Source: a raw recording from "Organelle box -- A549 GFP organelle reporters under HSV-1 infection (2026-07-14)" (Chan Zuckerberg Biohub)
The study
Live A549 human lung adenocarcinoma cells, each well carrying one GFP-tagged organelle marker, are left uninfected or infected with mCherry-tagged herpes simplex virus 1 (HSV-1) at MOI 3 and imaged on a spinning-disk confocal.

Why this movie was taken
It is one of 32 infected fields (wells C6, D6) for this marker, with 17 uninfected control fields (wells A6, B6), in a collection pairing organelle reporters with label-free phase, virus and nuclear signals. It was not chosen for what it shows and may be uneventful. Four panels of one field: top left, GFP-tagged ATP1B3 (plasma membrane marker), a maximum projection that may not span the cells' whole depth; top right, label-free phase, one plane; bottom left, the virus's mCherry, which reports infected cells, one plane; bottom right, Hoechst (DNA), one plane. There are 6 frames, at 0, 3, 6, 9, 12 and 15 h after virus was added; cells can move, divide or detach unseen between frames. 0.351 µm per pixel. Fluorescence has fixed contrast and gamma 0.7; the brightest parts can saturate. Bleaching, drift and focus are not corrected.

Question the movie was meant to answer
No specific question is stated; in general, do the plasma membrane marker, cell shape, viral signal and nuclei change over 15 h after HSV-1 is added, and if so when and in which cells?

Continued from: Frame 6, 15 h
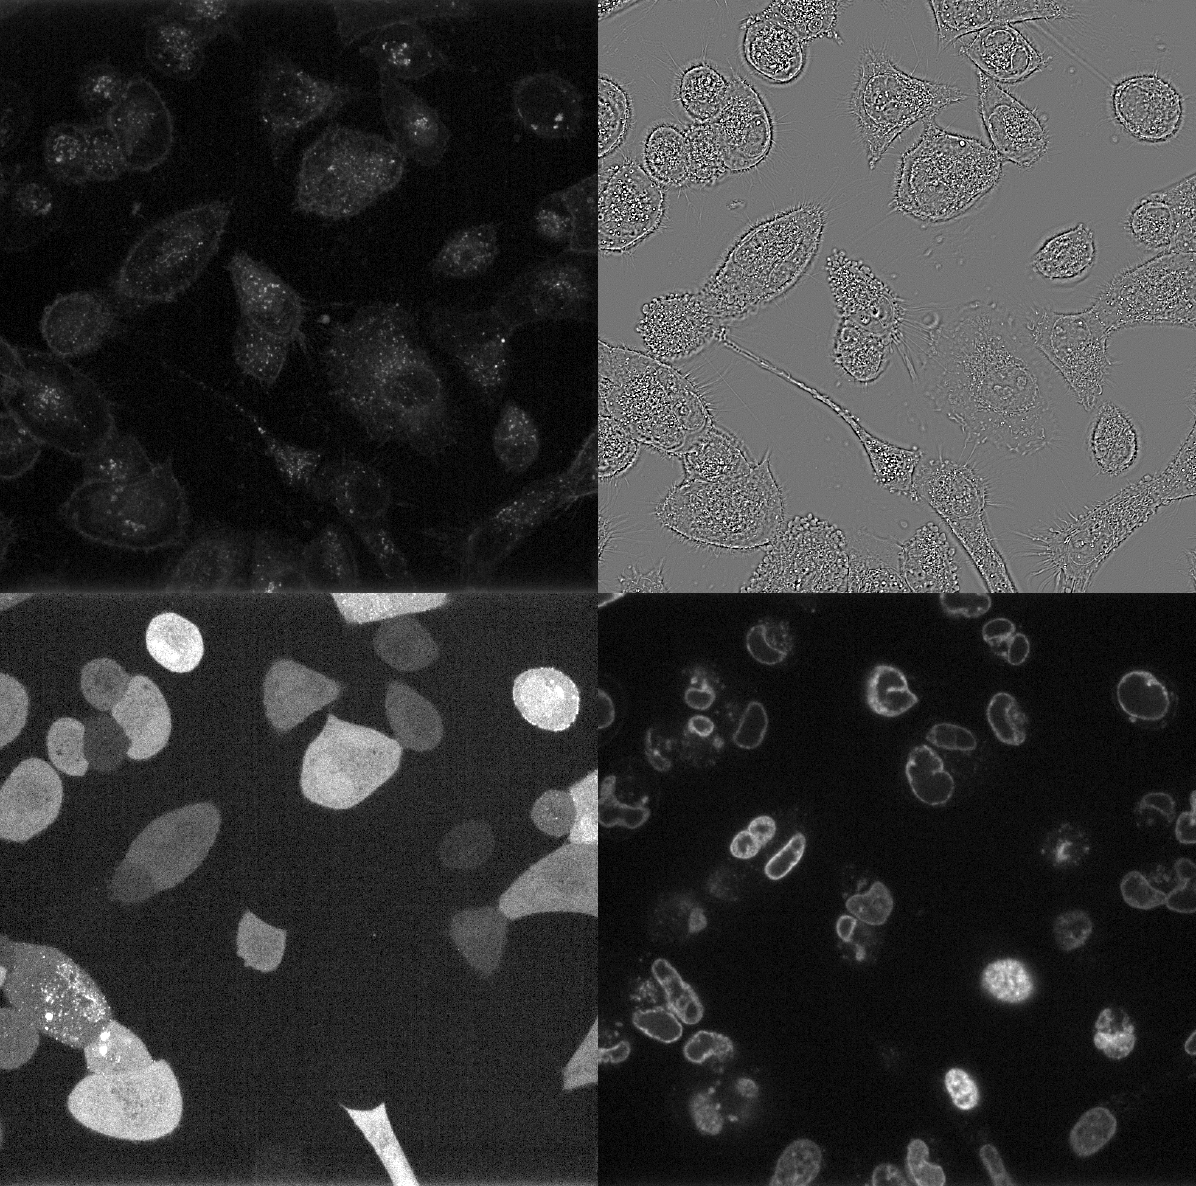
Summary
ATP1B3, a Na⁺/K⁺-ATPase subunit, marks the surface of A549 cells, whose adhesions initially hold them in an incomplete sheet. HSV-1 is known to take over nuclear transcription, build replication compartments and remodel adhesion and the cytoskeleton.

At 0 h, ATP1B3 lined cell borders and filled many puncta. By 3 h it had dimmed by about 30% almost everywhere, with mCherry still silent, and it kept falling to 15 h. mCherry appeared in a few cells at 6 h, rose strongly by 9 h and reached most cells by 15 h. Infected nuclei changed from diffuse chromatin to rims around dark spaces, probably because replication compartments pushed DNA outward. From 6 h gaps widened; by 9 h one strongly positive cell was drawn out and another retracted onto a thin tail, and by 12 h several were compact and the sheet had split into clusters. Rounding was not always terminal: one compact cell had become part of a broad, two-nucleus body by 15 h. One flat cell with diffuse chromatin stayed mCherry-dark.

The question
Largely answered. Viral signal begins between 3 and 6 h in a few cells, then spreads asynchronously (9–15 h). Nuclear change is the clearest match to infection: rims accompany mCherry or precede it, reaching about half of resolved nuclei by 12–15 h, but are rare in uninfected fields. Shape also changes: the brightest cells stretch, retract or round at 9–12 h, but some positive cells stay spread and some dark cells retract. One blebbing cell was already granular at 0 h. Uninfected sheets instead close their gaps and keep dividing.

ATP1B3 loses continuous borders and falls by at least two-thirds within cells over 15 h, as in two other infected fields. In three uninfected fields, signal around the nuclei falls only about 10–20%, so bleaching cannot explain the loss. It is associated with infection and starts before visible mCherry. Whether the pump is made less, removed from the membrane or degraded is not shown; host shutoff (PMC7925104) and viral remodelling of surface proteins (PMC7539533) are candidates. Loss of doubled borders as cells separate, and any handling difference between wells, could contribute.

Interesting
1. Chromatin rims can precede mCherry. Two upper cells have rimmed nuclei at 9 h with little or no mCherry, then clear signal at 12 h; one was already rimmed at 6 h. Replication may begin before the reporter is detectable. Fairly sure, since rims are rare without virus. Test: image every 15–30 min and stain for ICP4 and ICP8.

2. One infected cell may have fused with its neighbour (12–15 h), giving one body with two nuclei and no clear internal ATP1B3 border. This could spread infection directly between cells. Low confidence: fusion is rare in ordinary HSV-1 infections (PMC5962101), and respreading or overlap would also explain the diluted mCherry. Test: mix cells carrying different cytoplasmic dyes and image faster in 3D.

3. mCherry puncta have different fates. Most large puncta in the upper-right rounded cell have gone by 15 h, while its ATP1B3 puncta persist and a lower-left cell still holds many mCherry puncta. They could be assembly sites, degradative vesicles or aggregates. Fairly confident of the difference within this focal plane, unsure of its cause. Test: collect z-stacks and co-stain for capsid, TGN46 and LAMP1.

